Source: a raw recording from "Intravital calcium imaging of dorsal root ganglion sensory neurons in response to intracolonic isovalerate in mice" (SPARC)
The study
The authors image sensory neurons in the intact L6 dorsal root ganglion of live, isoflurane-anaesthetised NaV1.8-GCaMP6s mice. The ganglion is exposed by laminectomy, the spine is held in a stereotactic frame, and a rectal catheter delivers isovalerate (200 μM) into the colon. Separate mice get alosetron, a 5-HT3 receptor antagonist, 10 minutes before isovalerate, to test for a serotonergic contribution.

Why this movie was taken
It is one recording of many, from males and females, collected to compare activity at baseline and after isovalerate, with or without alosetron. This mouse is in the isovalerate group without alosetron. Single confocal view; grey is the calcium sensor GCaMP6s in NaV1.8 neurons, brighter when calcium rises. 419 frames, about 1 per second, 0 to about 424 s; 1.66 µm per pixel, so the field is about 850 µm wide. Lightly smoothed, gamma 0.7, one contrast throughout; movement is not corrected. Enema time and protocol step are not recorded, so the file may or may not include the enema. It was not chosen for what it shows and may be uneventful.

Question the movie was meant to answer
Does the activity of sensory neurons in the L6 ganglion change with intracolonic isovalerate, and how active are they without it?

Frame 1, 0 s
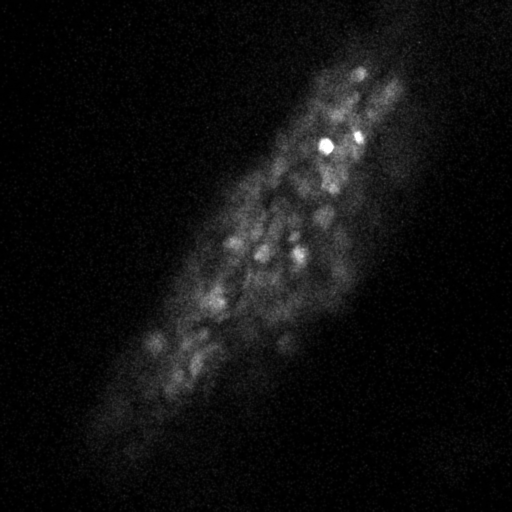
The L6 dorsal root ganglion houses cell bodies of sensory neurons, each sending one axon branch to the periphery and another into the spinal cord. NaV1.8 marks mostly nociceptors, and in mice L6 also receives colonic afferents through the pelvic nerve, so probably only a minority of these cells serve the gut. When a neuron fires, calcium enters its soma through voltage-gated channels and GCaMP6s brightens, then fades over seconds as calcium is cleared. Isovalerate is a microbial fatty acid. In other work it excites enterochromaffin cells, whose serotonin can drive 5-HT3 receptors on afferent endings; the experiment asks whether this reaches the ganglion as neuronal activity.

At this moment most of the ganglion is at low signal: crowded, dim somata form an elongated body, with darker gaps that could be unlabelled large neurons, vessels or fibre bundles. Two compact cells near one end are far brighter, the rounder about 25 µm across, a size that suits a small-to-medium neuron, and a handful of mid-ganglion somata are moderately bright. One frame cannot separate ongoing firing from strong sensor expression, chronically high calcium in a stressed cell, or better focus. Whether these cells fade, and whether dim ones light up, will tell; nothing yet ties any of them to the colon.

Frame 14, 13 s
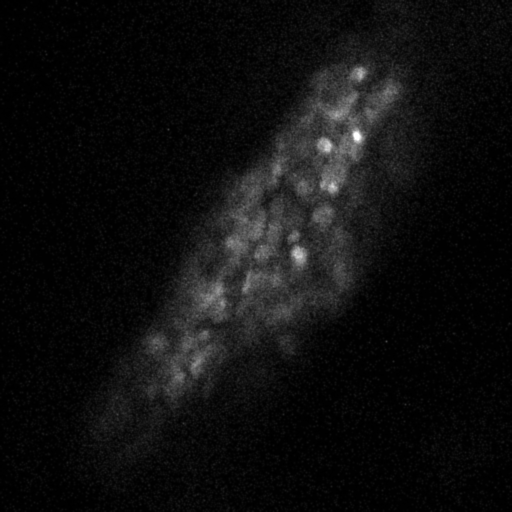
The rounder of the two brightest neurons is probably clearing calcium after firing that began before the recording. Its GCaMP6s signal falls steadily, mostly over the first 9 s, and by 13 s it is only moderately above its surroundings. Its close neighbour stays bright, so a general loss of focus is unlikely, and strong sensor expression alone cannot explain the round cell's starting brightness. A mid-ganglion soma also dims, while the bright one beside it holds; that steady cell could be firing tonically, or could simply have high resting calcium or more sensor.

Just below the bright pair, two touching somata about 18 µm apart light up almost together at 1-3 s and have faded by 9 s. Only the outer one fires again, at 11 s, so they are separate neurons that can be active together or alone. Shared input, weak coupling or chance could produce the first overlap. A mid-ganglion neuron nearer the opposite flank also fires at 4 s and is fading by 9 s. Activity is scattered, with no ganglion-wide rise, and its trigger is unknown.

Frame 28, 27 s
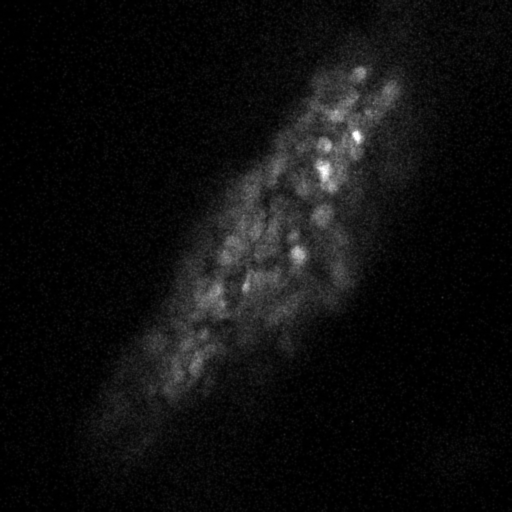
A neuron in the small cluster below the bright pair begins a stronger burst of firing. Its GCaMP6s signal is low at 20-22 s, clearly up at 25 s and higher still at 27 s. A rise spread over seconds suits repeated spikes adding calcium faster than the soma clears it, on top of this sensor's slow kinetics. The same neuron had already fired briefly at 15-16 s, when the outer cluster soma about 35 µm away was also bright; now it rises alone. In injured or inflamed ganglia, gap junctions can couple neighbours, but one overlap followed by a solo burst leaves shared input, weak coupling and coincidence all open.

The round neuron keeps dimming slowly, as expected during calcium clearance, while the compact bright cell and the mid-ganglion soma stay bright. Activity is not confined to the cluster: a soma near the opposite flank of mid-ganglion switches on at about 24 s, and a slender profile between them, perhaps a partly captured soma or an axon, brightens and fades every 7-9 s. These neurons keep their own timing, and the peripheral source of their firing is unknown.

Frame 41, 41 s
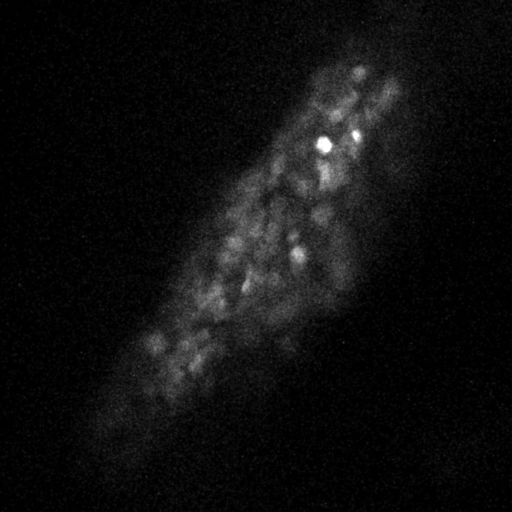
The round neuron near the end of the ganglion fires again, in a new burst. Its GCaMP6s signal stays low through 37 s, jumps within about 2 s from 38 s and is near its starting brightness at 41 s, while its compact neighbour hardly changes. This supports reading the opening fade as recovery from firing: a cell that clears calcium and then recharges is excitable, not simply overloaded. One observed onset cannot establish a rhythm. Repeated input from its peripheral ending, or spikes arising in the soma or axon, could both produce it.

In the cluster below, the neuron bright at 27 s dims as the outer soma, about 35 µm away, peaks at 29-30 s. The first then recovers by 33 s and stays active to about 40 s, after the outer one has faded. Their overlap changes from burst to burst, which suits two independently firing cells, though shared input remains possible.

Elsewhere the soma near the opposite flank keeps firing, another mid-ganglion soma brightens at about 33 s, and the slender profile repeats at 34 and 41 s. A round soma near the opposite end flickers, probably with focus. Several neurons are now active, each on its own schedule.

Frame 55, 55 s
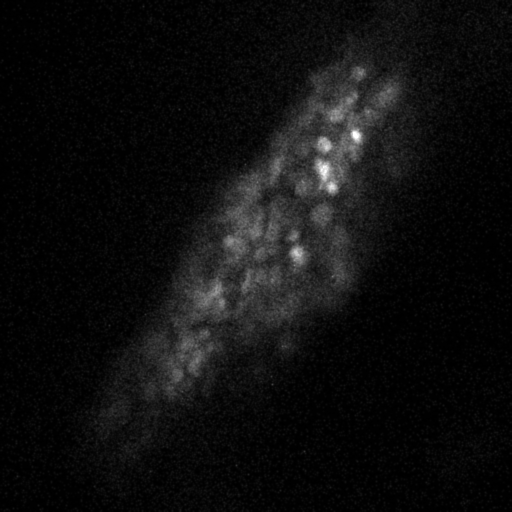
The round neuron is coming down from its second burst with much the same time course as its opening fade: GCaMP6s stays high to about 43 s, eases by 46-48 s and is only moderate by 53-55 s. It takes roughly twice as long to halve as the outer cluster soma's brief transient at 29-30 s, so firing probably tapers off while pumps and mitochondria clear a larger calcium load.

As it fades, two somata in the cluster below become active with staggered timing. The one nearer the round neuron falls quiet by 45 s, climbs again from 47-50 s and is bright by 53 s; its neighbour, about 35 µm further on, flickers at 41 and 51 s and brightens mainly at 53-55 s, so their signals overlap. Shared peripheral input, weak coupling or chance could explain this. A repeated order would favour a link.

The steady compact and mid-ganglion cells barely change. Near the opposite flank one soma finishes its firing by about 48 s and another fires at 51 s. The round soma near the opposite end sinks into its surroundings, more likely from a focus shift than from calcium clearance. The ganglion as a whole is not recruited.

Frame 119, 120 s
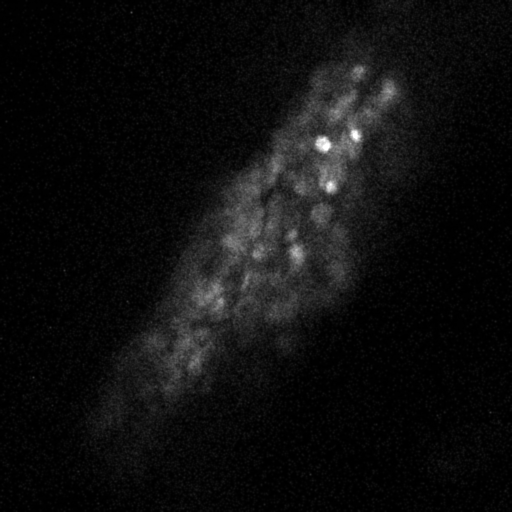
The round neuron fires a third and longer burst. Its GCaMP6s signal finishes fading after 66 s, rests near background from 76 to 98 s, rises at 106 s and holds a plateau for about 10 s, so it stays above half its rise for some 15 s, against 10 s in the second burst. Onset follows the second by 68 s.

The cluster somata do not keep the order seen at 53-55 s. The outer one fires at 70 s while the nearer is quiet, the nearer fires alone at 77-80 s, both are active on and off from 90 to 106 s, and only the outer one is bright at 118-120 s. This argues against a fixed relay and favours independent firing, perhaps with intermittent shared input.

Many other neurons take part. Mid-ganglion somata fire at 64, 69 and 113 s, a dim soma beyond the compact cell at 82 s, and a cell touching the round neuron starts at 99 s, before it. Two somata at the nearby end brighten from about 104 s; the steep rise of one and its later fall suit real calcium events. Recruitment is broad but staggered over some 15 s, as expected from independent neurons, and no common trigger is visible.

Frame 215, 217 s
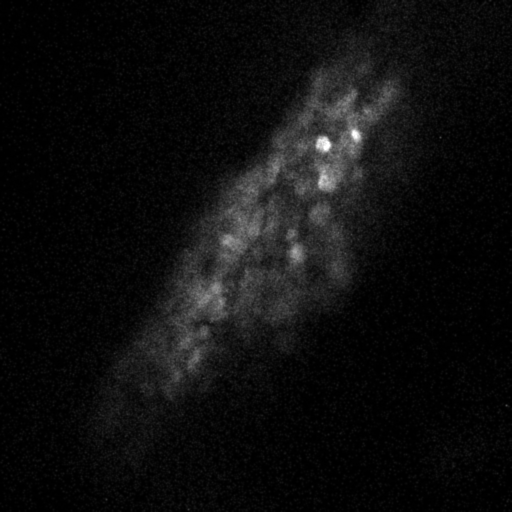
The round neuron completes another cycle and starts the next, firing at 152 s and again at 205 s after its pumps clear each calcium load. Its third burst has largely faded by 133 s; the next begins abruptly at 152 s, still leaves the cell bright at 162 s, and sinks towards background by 176-203 s. The burst from 205 s dips near 210 s and recovers, as if two volleys ran together. Onsets 46 and 53 s apart suggest a loose rhythm, and full recovery argues against progressive overload.

In the cluster below, the nearer soma fires repeatedly until about 203 s, while its outer neighbour is quieter but clearly active near 179 and 211-214 s. A third soma touching both brightens at 212-217 s, and the nearer one fires again at 217 s, so no fixed order holds.

A soma near mid-ganglion's opposite flank, mostly silent since 50 s, becomes persistently active: it fires at about 150 s, then is bright for nearly 20 s from 179 s and again from 204 s. Another flank soma and a cell just beyond the compact neuron fire at 178-183 s. These are local gains in activity; nothing identifies a colonic trigger.

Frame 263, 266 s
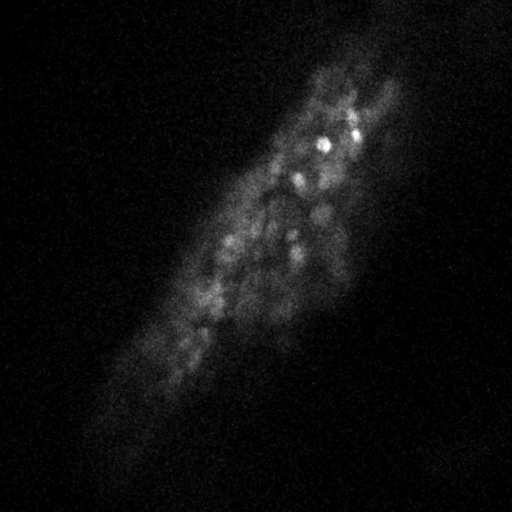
The round neuron finishes one burst and starts another. Its GCaMP6s signal is already moderate at 225 s, near background from about 241 to 258 s, then jumps at 259 s and is very bright at 266 s. Onset follows the last by 54 s, close to the previous interval, so its cycle is becoming fairly regular.

The outer soma of the cluster fires its strongest burst at 223-228 s and has mostly faded by 233 s; its once-busy neighbour gives only brief transients after 217 s. About 55 µm across the cluster, a soma that has been almost silent lights up from about 262 s, and the cell just beyond the compact steady neuron follows at 263 s. The round neuron leads both by 3-5 s. Shared peripheral input or weak coupling could do this, but so could chance among many active cells.

Near mid-ganglion's opposite flank, the persistently active soma brightens again at about 230 s and stays raised for over 30 s, while a small mid-ganglion soma fires at 236-245 s and a dim one beyond the cluster at 245 s. Activity is spread over separate neurons, with no evidence of a colonic trigger.

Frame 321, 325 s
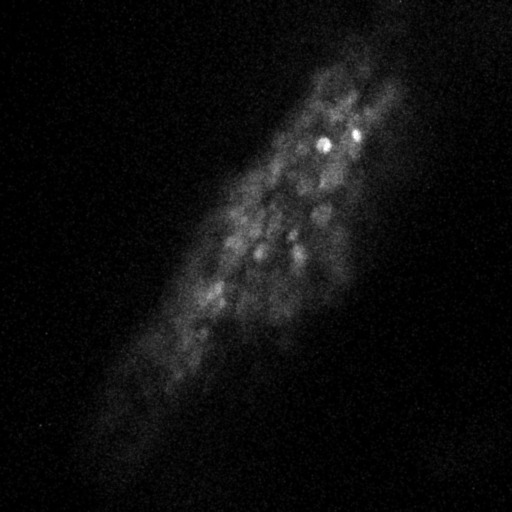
The three neurons that overlapped at 266 s do not behave as a fixed group. All have dimmed by 276 s, but when the round neuron next fires, at 313 s, the other two stay dim. That favours chance overlap, though intermittent shared input remains possible. A cell touching the round neuron fires at 277-288 s while the round one is quiet, so contact alone does not bind them.

The round neuron keeps its cycle, 55 s after the last onset. Its GCaMP6s signal is only moderate 10 s after being very bright, rests near background at 285-305 s, and is very bright again at 314 s, with a second rise near 321 s that keeps it high at 325 s. The previous burst was shorter, with no such second rise.

In the cluster below, one soma is active at 283 s and again at 311-314 s. At 290-297 s its touching neighbour, about 18 µm away, lights up more strongly. The busiest cluster soma is now nearly silent, whereas the soma near the opposite flank is raised again from 290 s for over 15 s. A mid-ganglion soma joins at 323 s. Individual neurons thus change in opposite directions, with no ganglion-wide shift that would suggest a colonic response.

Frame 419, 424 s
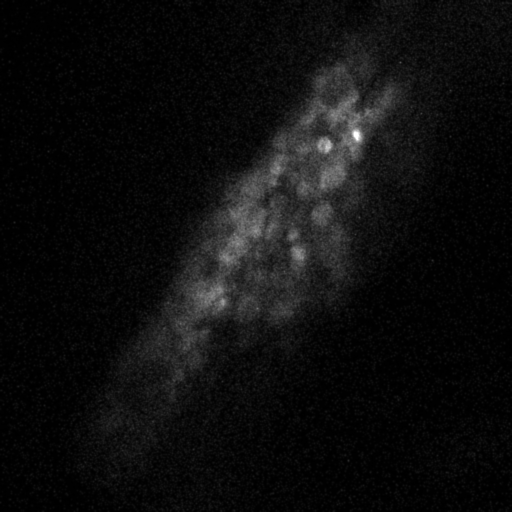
The round neuron is still cycling as the recording ends, so its calcium handling and excitability have held for seven minutes. Its GCaMP6s signal is near background at 369 s, jumps at 371 s, is only moderate by 383 s and rests from 390 to 423 s. A new burst is just beginning in the last frame, about 53 s after the previous onset. The 371 s burst is the shortest yet, above half its rise for about 7 s.

Other neurons keep their own timing. Across the cluster, the soma that joined at 266 s fires again at 361-370 s, this time before the round cell, while touching cluster somata fire at 347-350 and 367-370 s. The soma beside the steady mid-ganglion cell fires again at 406 s. A cell just beyond the compact steady neuron lights up at 413 s but stays dim during the 371 s burst, so a fixed link is unlikely.

Near mid-ganglion's opposite flank, one soma stays raised for most of this period with only brief dips, and its neighbour is bright at 339-352 and 366-380 s. This could be ongoing baseline firing or a weak response; without the enema time, the movie cannot separate them.

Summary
The L6 ganglion holds somata of NaV1.8 sensory neurons. Firing admits calcium through voltage-gated channels and brightens GCaMP6s, then pumps and organelles clear it over seconds. In this movie roughly 25 sites, most of them single somata, show at least one clear transient, spread along the ganglion; many other somata stay dim. The round neuron, already bright at 0 s, bursts again at about 39, 106, 152, 205, 259, 313, 371 and 424 s. The gaps are 68 s, then 46-58 s, so the cell becomes fairly regular. Each complete burst rises within about 2 s and stays above half its height for 7-15 s. The busiest cluster soma fires many transients from about 15 to 205 s, then weakens and is nearly silent after 310 s, while the outer one, about 35 µm away, keeps firing to about 410 s. A soma near mid-ganglion's opposite flank does the reverse: brief bouts at first, then raised for most of the time after about 178 s. The compact neuron stays bright throughout, from high resting calcium, strong expression or tonic firing; its signal is clipped, so smaller changes would be hidden.

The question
This movie answers partly at best. It shows considerable activity: many neurons fire repeatedly, one of them almost periodically, and their onsets coincide no more than independent timing would give. It cannot show whether isovalerate changes this, because the enema time is unknown and the recording may lie wholly before or after it. Individual cells change in opposite directions, one gaining and one losing activity between about 178 and 220 s, and detected transients become fewer in the last third, perhaps partly because cells dim or drift out of focus. Neither is a shared response. No neuron is identified as colonic, and in other work colorectal neurons are under 10% of L6 cells (PMC6513768). A review of intracolonic isovalerate imaging reports higher basal activity in females and only 2.2% of their neurons responding (PMC13257258), so ongoing firing could easily mask a response here. One mouse without alosetron cannot test serotonin's role.

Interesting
1. The round neuron bursts about every 53 s from 106 s onward, with gaps varying by only 8%. It could follow rhythmic bladder or colonic contractions, vessel movement in the ganglion, or an intrinsic pacemaker in soma or axon. The rhythm is fairly sure, its cause unknown. Record colonic and bladder pressure simultaneously, then block the nerve distal to the ganglion with lidocaine: intrinsic bursts should persist.

2. Two neurons change in opposite senses. The busiest cluster soma loses its transients after about 205-220 s while its outer neighbour continues, and the flank soma becomes persistently active from about 178 s. Changed peripheral input, adaptation or inhibition could explain this; a general focus shift fits poorly, because the outer neighbour keeps firing and the quietened cell's resting signal falls only slightly. Volume imaging with a calcium-independent marker and a logged enema time would test it.

3. The round neuron's burst widths alternate from 39 s: about 10, 15, 10, 13, 9, 11 and 7 s, while shortening overall. The 205 and 313 s bursts contain a second rise, so some long bursts may be two volleys. Residual calcium or an adaptation current might limit the next burst, but seven widths would alternate like this by chance about one time in ten. Longer, lower-gain recordings, with calcium-activated potassium channels blocked, would test it.

